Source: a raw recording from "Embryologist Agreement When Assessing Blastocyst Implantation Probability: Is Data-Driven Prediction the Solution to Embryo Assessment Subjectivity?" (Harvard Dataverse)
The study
Embryologists and a model graded videos of human IVF embryos for implantation probability, and three embryologists also gave morphology scores. There are no treatment or control groups. The grade and outcome of this embryo are not given.

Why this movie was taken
It is one recording of many, collected so that assessments of the same embryos could be compared; it was not chosen for any particular event and may be uneventful. It shows one living human embryo in a round culture microwell of a time-lapse incubator (EmbryoScope-type, inferred). Grey is label-free transmitted light at one focal plane, with no fluorescent marker; the large ring is the wall of the well. Single panel, 468 frames about 15 min apart (slightly uneven), from 0.6 h to 117.4 h on the instrument's clock; frame 100 = 25.4 h, 200 = 50.4 h, 300 = 75.3 h, 400 = 100.3 h. Clock zero is inferred to be insemination. Insemination method, culture conditions and pixel size are unknown; no stimulus is recorded. Compressed video, reduced from 500 to 360 px, fixed contrast, no registration, corner labels blanked. Abrupt whole-field changes of position, focus or brightness are probably from the instrument or dish handling. Structures out of focus may be missed.

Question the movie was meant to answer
What can be seen of this embryo's development during the recording, when does each change happen, and what would an observer have to judge it by?

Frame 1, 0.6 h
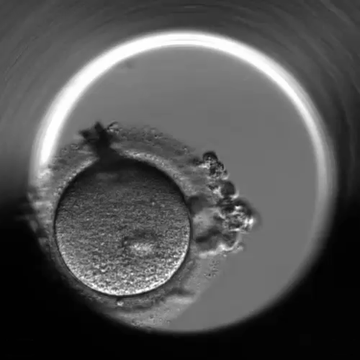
The system is a newly inseminated human egg, a single large cell carrying the maternal cytoplasm, mitochondria and stored mRNAs that will run the first days of development. Around it lies the zona pellucida, the glycoprotein coat that binds sperm and later holds the blastomeres together. Remnants of the cumulus-corona cells that nursed the oocyte in the follicle still cling at two places: a loose chain of rounded cells on one flank, and a dark, compact tuft, probably also cumulus, seated on the zona.

In human eggs generally, sperm-triggered calcium oscillations release the metaphase II arrest. The second polar body then leaves within a few hours, two pronuclei form and fade by about a day, and cleavage follows. The embryonic genome takes over around the 4- to 8-cell stage, before compaction and blastocyst formation. This recording asks which of these steps can be seen, and when.

At 0.6 h the egg is one round, undivided cell with evenly granular cytoplasm, nearly filling its zona, and no pronuclei are visible, as expected so early. Neither polar body can be identified with confidence, so meiotic stage and fertilization cannot be judged yet. A brighter patch may be an organelle cluster, a surface dimple or a first polar body lying out of focus over the egg; it lacks a pronuclear outline. Imaging this soon, with most cumulus removed, probably points to ICSI, but the frame cannot prove it.

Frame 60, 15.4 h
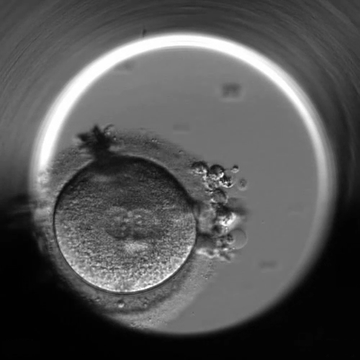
The egg has been activated and is now a two-pronucleus zygote, which supports normal fertilization. A faint pronuclear outline shows at 8.1 h and is clearer at 10.4 h. By 12.9 h two round pronuclei lie side by side, and by 15.4 h the pair is nearer the egg's centre, with small round bodies, probably nucleolar precursors, gathered toward their shared border.

In other human zygotes, microtubules from the sperm-derived centrosomes and dynein draw the pronuclei together, and chromatin and nucleolar precursors collect where they meet, readying both genomes for the first spindle. The same machinery probably acts here, while DNA replicates unseen.

A second bright patch, present by 3.1 h near the cumulus-side cortex, fits the time of second polar body release and could be that body lying out of focus over the egg. It is faint by 15.4 h, so this stays a guess. The original patch persists without becoming a pronucleus. The attached cumulus cells round up and loosen, probably deteriorating.

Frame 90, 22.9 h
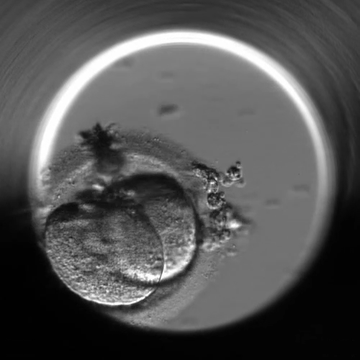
The zygote has completed its first mitosis and is now a two-cell embryo. The pronuclei stay paired and keep visible nucleolar precursors through 19.4 h, then vanish by 19.6 h, so their envelopes have broken down to release both parental genomes to the spindle. The coarse cytoplasm turns finer and more even over the next half hour while the egg stays round, probably because organelles redistribute as CDK1 activity rises. The spindle itself cannot be resolved.

Cytokinesis falls between 21.9 and 22.1 h, about 2.5 h after the pronuclei fade, with no furrow caught. An actomyosin ring probably pinched the cell, leaving two similarly sized blastomeres whose overlapping outlines suggest a division plane tilted to the view. Division without growth frees space inside the zona, and the blastomeres draw apart in it by 22.9 h. Small bodies then appear at the cleft and could be fragments shed during cleavage, or polar bodies. No nuclei are clear yet, so equal chromosome segregation cannot be judged. In one series of blastocysts chosen for transfer, pronuclei faded at about 24.8 h and two cells formed at about 27.2 h (PMC4074839), so this first cleavage is early, if clock zero is insemination, but the fading-to-cleavage interval is ordinary.

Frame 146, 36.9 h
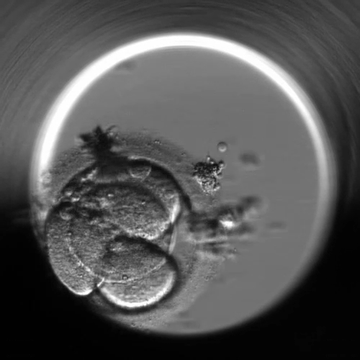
The embryo passes through its second cell cycle and reaches the four-cell stage, one blastomere dividing about 2 h before the other. By 25.1 h the two daughters have rounded up, as the cortex probably relaxes after cytokinesis, and they stay undivided through 34.1 h. Over those hours they presumably replicate DNA and prepare for mitosis using mainly maternal RNAs and proteins, but no nucleus is convincingly resolved.

By 34.4 h the blastomere farther from the loose chain of cumulus cells has split while its sister remains whole, giving three cells. The sister is caught at 36.6 h with a cleavage furrow indenting its free margin, direct evidence of the contractile ring at work, and by 36.9 h it is two cells. Four overlapping outlines, at different depths, suggest a roughly tetrahedral packing within the zona. The second cycle thus lasted about 12 h for the first cell and 14.5 h for its sister, which argues against direct cleavage to three cells. In other human embryos the three-cell stage also averages a little over 2 h (PMC4074839).

Small bodies cluster beside the blastomeres, probably cytoplasmic fragments; a rounded one against the zona could be a polar body.

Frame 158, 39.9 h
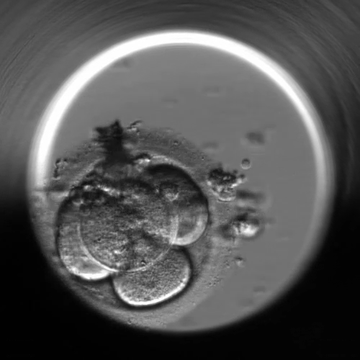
The embryo stays at four cells and settles into its new packing after the second round of cleavage. Most of the rearrangement falls between 36.9 and about 37.9 h: the blastomere on the side of the small rounded body spreads outward to the zona, and the cell lying across the others gains a rounder outline. By 38.4 h one cell overlies three peripheral ones, which supports the earlier tetrahedral reading. Cortical tension probably rounds the cells just after cytokinesis, and they then slide into the free space because adhesion is still weak; compaction normally comes later.

From 38.4 h on, arrangement and cell number hold steady, consistent with interphase of the third cycle, although no nucleus is convincingly resolved. The shift at 39.9 h moves embryo and cumulus together, probably from handling.

The rounded body now overlaps the spreading blastomere, so it was probably displaced within the perivitelline space; polar body or fragment remains open. Fragments persist at the cumulus-side cleft.

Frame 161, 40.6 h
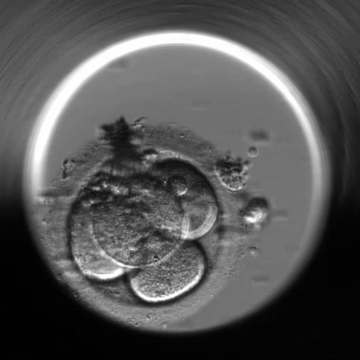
The embryo stays at four cells with no cleavage furrow, consistent with interphase of the third cell cycle. One blastomere still overlies three peripheral ones, and their outlines and the clefts between them hold from 39.9 to 40.6 h. Over 45 minutes this is unremarkable: in other human embryos the four-cell stage usually lasts many hours while DNA is copied and transcription from the embryo's own genome slowly builds. Neither process is visible here, and no nucleus is convincingly resolved.

The embryo, its zona and the attached cumulus cells drift and turn slightly together within the well. A cleavage-stage embryo has no motility of its own, so this is probably passive rolling. Because the movement continues over successive frames, the shift at 39.9 h need not have been a single handling jolt.

The small rounded body keeps its place over the spreading blastomere as the embryo turns, so it is probably wedged in the perivitelline space; its identity remains open.

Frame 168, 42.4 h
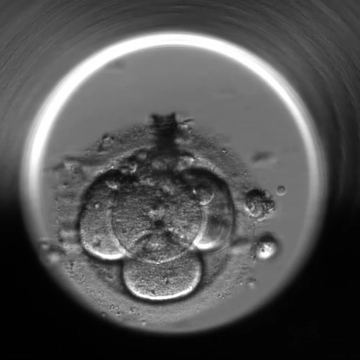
The embryo remains at four cells, with no furrow or new cell border, so the third cleavage has not begun by 42.4 h. The four-cell stage has now lasted at least 5.5 h, still consistent with interphase, though no nucleus is convincingly resolved.

The embryo rocks as one body with its zona and attached cumulus remnants, slightly at first; it tips back by roughly 10 degrees at 41.9 h, then swings about 25 degrees the other way by 42.4 h, for a net turn near 20 degrees. Outlying cumulus debris moves along with it, probably tethered by residual matrix, and the reversal is what passive rocking would give rather than blastomeres migrating past one another. A slight tilt probably accompanies the turn: the inner edge of the blastomere opposite the cumulus tuft now shows through the overlying cell, and the three lower cells appear more evenly spaced around it. This strengthens the tetrahedral reading, without proving that the contacts changed.

The blastomeres keep distinct, rounded outlines with deep clefts between them, as expected before compaction. The small rounded body stays with its neighbouring blastomere and comes into clearer focus, but no feature settles whether it is a polar body or a fragment.

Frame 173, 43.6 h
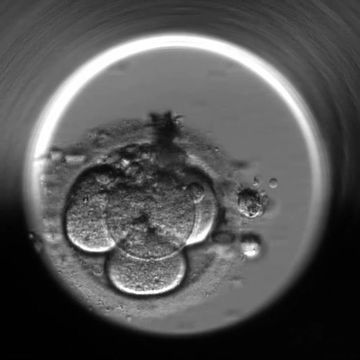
The embryo is still at four cells, with no furrow or new border, so the four-cell stage has now lasted at least 6.7 h and third-cycle interphase remains the simplest reading, though no nucleus is convincingly resolved.

The turning largely stops after 42.4 h. The embryo then shifts with its zona and cumulus toward the well wall between 43.1 and 43.4 h. The blastomere bearing the small rounded body shows a narrower crescent afterwards, and the dark meeting point of the three lower cells becomes two spots. A passive tilt probably explains both, although blastomeres adjusting their contacts beneath the overlying cell is possible. Clefts stay deep, with no sign of compaction.

Beside the embryo, a detached cell, probably cumulus, changes shape between frames as small round vesicles appear at its edge. This resembles membrane blebbing, in which cortical contraction pushes out weakly anchored membrane. It probably reflects a dying cell and supports the earlier reading of cumulus deterioration.

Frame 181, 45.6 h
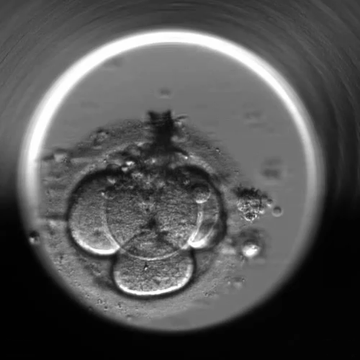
The embryo stays at four cells with no furrow or new border, so this stage has now lasted at least 8.7 h. Third-cycle interphase is still the simplest reading; in other human embryos the next cleavages usually begin some hours later. The cytoplasm of the blastomere nearest the well wall looks somewhat smoother at 45.4 and 45.6 h, which could be organelle redistribution before mitosis, but focus or compression could produce the same change, and no nucleus is resolved.

The inner edge of the lowermost peripheral blastomere, seen through the overlying cell, forms a clearer arch by 45.6 h, and its free edge is slightly flatter. The cells are probably making small adjustments to their contacts, or tilting slightly; deep clefts argue against compaction. Fragments at the cumulus-side cleft also shift, mainly after 44.9 h, so they remain loose in the perivitelline space.

The detached, probably cumulus, cell has become a lumpy cluster of vesicles, with others floating nearby, supporting blebbing and breakdown.

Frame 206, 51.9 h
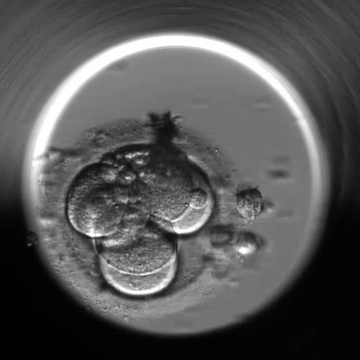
The embryo enters its third round of cleavage, ending the four-cell stage after about 10.5 h and reaching six cells. Four outlines persist at 47.1 h, when the blastomere nearest the well wall has become strikingly smooth. By 47.4 h this cell has split, with a cleft between two daughters, and one daughter then slides beneath the overlying cell. This supports reading its smooth cytoplasm as preparation for mitosis.

The overlying cell is still whole at 48.6 h, is indented by a furrow at 48.9 h, and is two rounded cells by 49.1 h, one over the lowermost blastomere and one over the cell bearing the small rounded body. Both cells that have divided are daughters of the two-cell blastomere that cleaved first, so the 2 h lead of that lineage has carried through, after cycles of about 13 and 14.5 h. Such asynchrony is common in human embryos. By 51.9 h the daughters settle into closer contact, but clefts remain, so this is not compaction.

The lowermost and body-bearing cells, descended from the slower sister, show no division by 51.9 h, which makes six the best count, although overlap could hide a cell. Fragments regroup at the cleft beside the cumulus tuft, probably displaced by the dividing cells.

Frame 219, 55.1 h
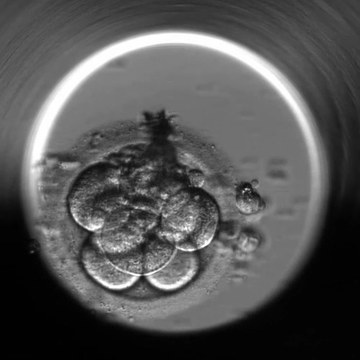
The embryo completes its third round of cleavage, reaching about eight cells as the slower lineage catches up. The cell bearing the small rounded body changes abruptly between 51.9 and 52.1 h: a smaller, rounder profile bulges out on its free side, with new overlapping borders beside it, so it has probably divided. The lowermost blastomere is single at 52.9 h, indented by a furrow at 53.1 h and fully two by 53.4 h. The similarly sized daughters stand apart across a dark cleft, then press together with their shared border visible through the overlying cell. An actomyosin ring probably pinched it in about half an hour.

These two cells descend from the second-cleaving sister. Their cycles lasted about 15 and 16.5 h, longer than those of the other lineage, so the four-cell blastomeres divided in the order their parents did. The whole step from five to eight cells took about 6 h, against a mean near 10 h in one series of transferred blastocysts (PMC4074839).

The rounded body slips into the open perivitelline space as its neighbour divides, confirming that it lies outside that blastomere.

After 53.6 h the cells mostly settle. Overlap still prevents a direct count, and deep clefts show that compaction has not begun.

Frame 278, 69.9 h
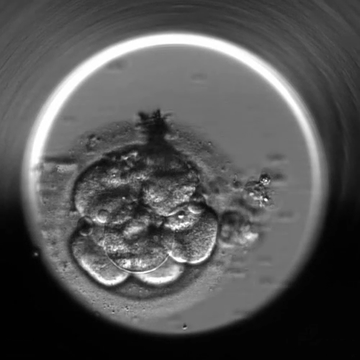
The embryo spends most of this interval in a long pause around the eight-cell stage, with slow repacking and no clearly resolved furrow. The two lowermost daughters stay undivided from 55.1 to 69.9 h, so their current cycle exceeds 16 h. In other human embryos, the main wave of embryonic transcription comes at about this stage, and the pause may reflect it.

From about 62.6 h, a blastomere beside the cumulus tuft spreads into the niche where the small rounded body sat, and its border sharpens by 69.9 h. The body is squeezed and nearly hidden around 65-67 h, then stands out again at the same niche by 68-69 h, so it was partly covered and never left. One lowermost daughter slips farther beneath the overlying cell, and the contour beside the tuft smooths. Adhesion may be starting to rise, but deep clefts elsewhere argue against overt compaction. Small round bodies come and go at the wall-side cleft from about 61 h, most distinct near the end; these are probably fragments moving in the perivitelline space, though a hidden division cannot be excluded. The blastomere next to the rounded body's niche holds a small dark-rimmed inclusion from about 64 h, a vacuole or possibly a nucleus.

The detached cell swells a pale bleb from 63.4 h that lasts to about 69 h and is gone by 69.9 h, probably ruptured, supporting its death.

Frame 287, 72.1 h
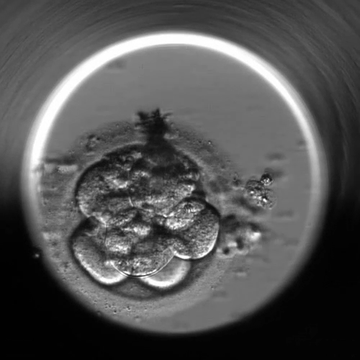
The embryo is becoming active again after its long pause, with blastomeres reshaping against one another, but no division can be confirmed. The overlying cell is the closest candidate. A dark line crosses its lower part from 70.6 to 71.4 h, and by 72.1 h its free arc is tighter and narrower, with separate lobes toward the well wall. Cytokinesis after more than 20 h would do this. However, the line appears just as one lowermost daughter emerges further from beneath the cell and fades by 71.6 h, so it is at least as likely to be the underlying cleft showing through.

That daughter looks rounder as it emerges, reversing its earlier slip. Beside the cumulus tuft, a blastomere's rounded inner border gives way to a broader, less distinct one by 72.1 h. In the wall-side group, a convex lower border that was sharp at 70.1-70.6 h also blurs. Either spreading contact or a small change of focal level could soften these borders. Cadherin-based adhesion may be rising, but deep peripheral clefts still argue against overt compaction.

A small round body keeps its place in the wall-side cleft throughout, faint but recognizable at 72.1 h. It neither grows nor joins the blastomeres, which favours a wedged fragment over a new cell.

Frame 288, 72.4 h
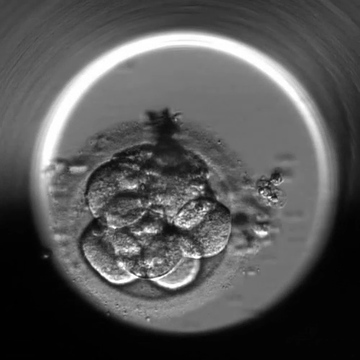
The embryo shows no new division here; its blastomeres hold their arrangement while the view of them changes. In the group between the cumulus tuft and the well wall, a rounded profile with a smooth convex border facing the lower cells stands out at 72.4 h, where borders were indistinct fifteen minutes earlier. A daughter rounding up after cytokinesis could look like this. However, the same convex border was sharp in the same cell about two hours before, and it returns in the very frame in which the well and embryo jump together. A cell already present has therefore most simply come back into focus.

The overlying cell, the two lowermost daughters and their deep clefts are unchanged, and the round body stays wedged in the wall-side cleft. The embryo is still in its long pause, neither overtly compacting nor visibly cleaving, and its cell number remains about eight, with overlap hiding the rest.

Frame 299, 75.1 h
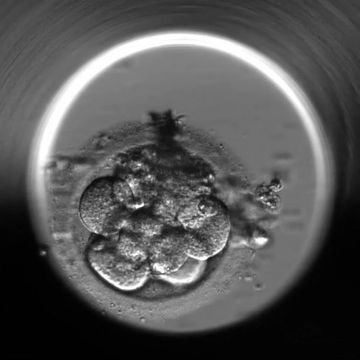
The embryo is in its fourth round of cleavage, and the blastomere nearest the well wall has just divided. From 73.4 to 74.4 h this cell is broad and increasingly rounded, with a smooth arc reaching toward the cumulus tuft, as a cell stiffening for mitosis would be. By 74.6 h a smaller, rounder cell stands in its place, and granular lobes fill the space it left; by 75.1 h a small rounded profile overlaps its inner edge. A change this abrupt fits cytokinesis between two frames, although no furrow is caught. The sister probably lies among the granular lobes toward the tuft, but it is not clearly outlined, and some lobes may be fragments.

This ends a pause of about 21 h since the last third-round division at 53.4 h. In one series of transferred blastocysts the ninth cell appeared at about 73.5 h (PMC4074839), so the embryo reached eight cells early but left that stage at an ordinary time.

The overlying cell's lower arc draws in as a cleft deepens beside it from 73.6 h, through reshaping or another division. Rounded outlines and deep peripheral clefts show that compaction has not taken hold.

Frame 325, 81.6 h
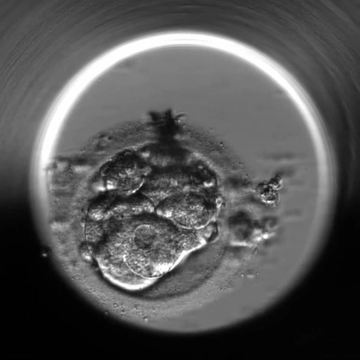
The embryo compacts for the first time, then partly loosens. The wall-side blastomere still bulges at 75.1 h, but flattens against its neighbours by 77.4 h. Clefts then fade around the mass, and by 80.6 h the lower cells share a nearly continuous, smooth contour, drawn away from the zona. In other mammalian embryos, cortical actomyosin tension pulls cells together while E-cadherin holds the contacts, and these probably act here. Fully compacting human embryos began at about 80 h on average in one cohort, most with 11 or more cells (PMC9883889); the count here is unreadable.

The loosening is abrupt: borders open at 80.9 h, and by 81.6 h curved edges surround several blastomeres. Most morulae in that cohort loosened and recompacted at least once, and only about 29% of these did so together with further cell division, so relaxing contacts are as good an explanation as mitotic rounding. A granular cell between cumulus tuft and well wall stays outlined and may be excluded; small bodies also collect at the margin.

A sharp round body appears in the lower mass by 78.9 h. By 81.6 h a similar, larger one sits centrally in an outlined blastomere, which makes a nucleus likely, though a vacuole is possible and the two views need not show the same cell.

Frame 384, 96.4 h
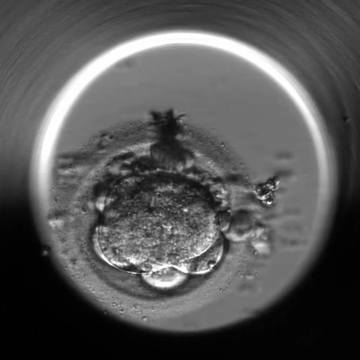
The embryo recompacts into a morula and may be starting to move fluid. The borders seen at 81.6 h close again by 83.1 h, leaving one granular mass with a mostly smooth lower edge, so the loosening lasted about 2 h. Adhesion and cortical tension probably pull the mass together, and by 96.4 h it is rounder and has withdrawn from the zona beside the cumulus tuft. Small bodies and debris stay outside it there, supporting exclusion of fragments and perhaps of the granular cell, whose fate is unclear.

From about 84.6 h a pale, thin-walled crescent lifts from the wall-side lower margin and broadens. A second bulge forms on the opposite flank by 90.9 h, and a bright dome appears between them by 94.9 h. In other mammalian embryos, outer cells seal with tight junctions and pump sodium inward, drawing water after it. These bulges could be early fluid pockets, flattened outer cells or blebs. The crescent turns granular by 94.9 h, which favours an outer cell; no blastocoel is resolved.

The round body is gone by 81.9 h, fifteen minutes after it was sharpest and as the borders around it shift. Nuclear breakdown at mitosis would do this, but so would the cell turning out of focus during recompaction, and no daughters can be assigned.

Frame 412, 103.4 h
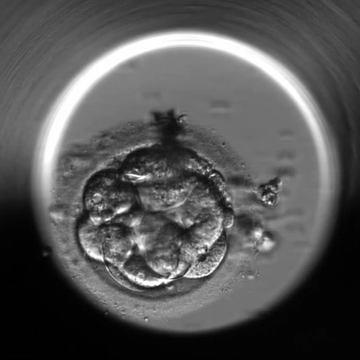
The compact morula opens out again, probably as it starts to cavitate. At 96.4 h its cells are fused into one granular mass. Borders return from 97.6 h, and by 99.9 h rounded cells stand apart around dark clefts. The embryo meanwhile swells to fill most of the perivitelline space, including the cumulus side.

By 102.1–103.4 h smooth, granule-free areas lie between the central cells, crossed by thin, taut borders. These are probably several small fluid pockets that may later join into a blastocoel. In other mammalian embryos, Na/K-ATPase draws water inward behind tight junctions, and the fluid can pry contacts apart. Decompaction alone would reveal borders, but explains the swelling and clear areas less well. The lobed outline and lack of a single cavity keep this provisional; trophectoderm and inner cell mass cannot be distinguished.

The flank bulge, granular and carrying a persistent dark inclusion, now looks more like a cell than a fluid pocket. The wall-side crescent keeps its thin margin, its identity still unclear.

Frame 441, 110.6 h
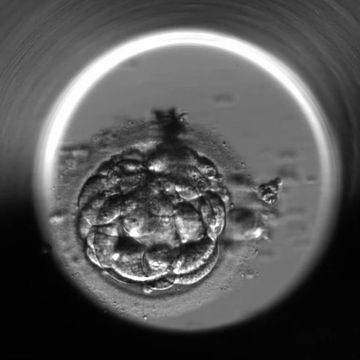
The embryo enlarges its fluid spaces, a large cell divides inside it, and it then abruptly loses most of its fluid and starts to reopen: an early blastocyst collapsing and refilling. From 104.6 to 108.1 h the smooth clear areas broaden and outer cells stretch into a thin rim along the lower margin, as nascent trophectoderm would. This strengthens the cavitation reading and makes the wall-side crescent most likely a flattened outer cell.

A rounded, granular cell on the wall-side flank bulges inward from 104.9 h and is larger by 107.1-108.1 h. At 108.6 h it is a smooth sphere; by 108.9 h a cleft separates two lobes in its place. It had probably rounded for mitosis and has now divided, so it was one blastomere and not an inner cell mass.

The clear areas shrink from 108.9 h and are nearly gone by 109.4 h. Granular cells fill the centre and the outline narrows by about 7%, near a fifth of the volume if it shrank evenly. Leaking junctions or cortical contraction could expel fluid. The division comes just before the loss and could have opened a junction, but one coincidence cannot show cause, and a focus change may contribute. By 110.6 h clear pockets reappear among many smaller profiles, suggesting resumed pumping and more cells.

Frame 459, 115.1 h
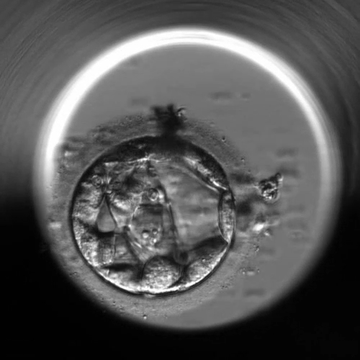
The embryo has become a blastocyst with one dominant blastocoel, refilling within about 4 h of its collapse. Clear pockets widen around the inner cells from 111.4 to 112.1 h. By 112.9-113.6 h those on the flank away from the well wall have merged into a large cavity. The lobed outline rounds up and the embryo widens by roughly 12% from 110.6 h, closing the gaps beside the zona. This supports sodium-driven water entry behind resealed junctions, with hydraulic pressure probably prying contacts apart and stretching the outer cells into a rim. That rim is now recognizable trophectoderm, though its cells are few and still thick in places.

A rounded cell hangs among the inner cells from about 111 h. It is roughly four-fifths as wide as the large cell that split at 108.9 h, about right for one of its daughters, though that link was not followed through the collapse. It and its neighbours shift toward the wall side, losing their round outlines by 115.1 h, probably through renewed adhesion. They could form the inner cell mass, but a taut border and a remaining teardrop pocket suggest cells still bridging the cavity, so its extent is not yet gradable.

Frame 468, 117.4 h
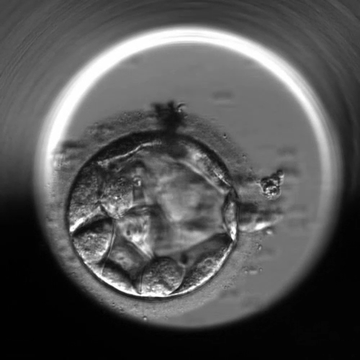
The blastocyst keeps expanding while the cells beside its cavity continue to rearrange. It widens by roughly another 5% by 117.4 h, pressing against the zona without visible hatching, so fluid pumping probably still outpaces leakage.

The teardrop pocket disappears by 115.6 h, perhaps squeezed shut or drained into the blastocoel, and the taut border across the cavity retracts toward the wall side as bridging cells probably lose contacts. Folds and a strand remain. An elongated wall-side cell narrows around 116.1 h; by 116.6 h a cleft separates a rounded lower cell from granular cytoplasm above. This fits cytokinesis, though two existing cells pulling apart is possible.

Rounded outlines return on the wall side from 115.6 h, so the adhesion inferred at 115.1 h was transient or only apparent. These loosely packed cells are the best inner cell mass candidates, but not a compact one. The trophectoderm has few, thick cells, several bulging inward. The recording ends with a cavitated blastocyst; implantation potential cannot be read from it directly.

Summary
A fertilized human egg divides without growing, using maternal stores until its own genome takes over. Its cells then adhere, seal an outer epithelium and pump fluid inward. Here the egg, single-celled at 0.6 h, showed two pronuclei by 12.9 h, which faded between 19.4 and 19.6 h. It had two cells by 22.1 h, three by 34.4 h and four by 36.9 h. The third round began at 47.1-47.4 h and reached about eight cells by 53.4 h; the lineage that cleaved first stayed ahead. A pause of about 21 h followed, ended by a division at 74.4-74.6 h. The blastomeres compacted by 80.6 h, loosened at 80.9 h and recompacted by 83.1 h. Borders returned from 97.6 h, and clear pockets appeared by 102-103 h, probably as outer cells moved sodium and water inward. A large rounded cell divided at 108.6-108.9 h, and the pockets largely vanished by 109.4 h, probably by collapse. By 113-115 h one dominant cavity had formed, and the blastocyst was still expanding within its zona at 117.4 h.

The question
The movie answers this partly. Pronuclei (12.9-19.4 h), the first cleavage (21.9-22.1 h), the four-cell stage (36.9-47.1 h) and the final blastocyst (112.9-117.4 h) are clear. An observer could judge these by pronuclear outlines, cell borders and furrows, cleft depth, merging contours and cavity size. The third cleavage (47.1-53.4 h) can be followed cell by cell, although one of its divisions is only probable and overlap prevents a direct count. Most later divisions, compaction (77.4-83.1 h) and the start of cavitation (96.4-103.4 h) are only bracketed, because a single focal plane hides cells. Second polar body release, most blastomere nuclei, the extent of the inner cell mass, chromosome content and implantation potential cannot be established.

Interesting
Compaction was reversible: contours merged by 80.6 h, opened at 80.9 h, and merged again by 83.1 h. In one cohort about 60% of human morulae did this, fewer than a third of them with further cell division (PMC9883889), so immature adhesion may explain it as well as mitotic rounding. I am fairly sure of the loosening but not its cause. Imaging E-cadherin, myosin and chromatin in donated research embryos could separate the two.

Several small pockets apparently preceded the cavity, which largely disappeared by 109.4 h and re-formed within about 4 h. The loss followed within half an hour of a large cell dividing, so a junction opened by mitosis is possible; contraction is another cause. Confidence in the loss is moderate, since focus may contribute, and in the link low, since it rests on one event. Z-stacks, a junction-permeability tracer and Na/K-ATPase or myosin inhibition could test it.

The final trophectoderm appears to have few, thick cells, several bulging inward, beside a loosely packed inner group. The long eight-cell pause, cell exclusion or uncompleted divisions could have limited cell number. Confidence is low to moderate. Counting nuclei, with CDX2 and NANOG staining and single-cell ploidy analysis of comparable research embryos, would test this.

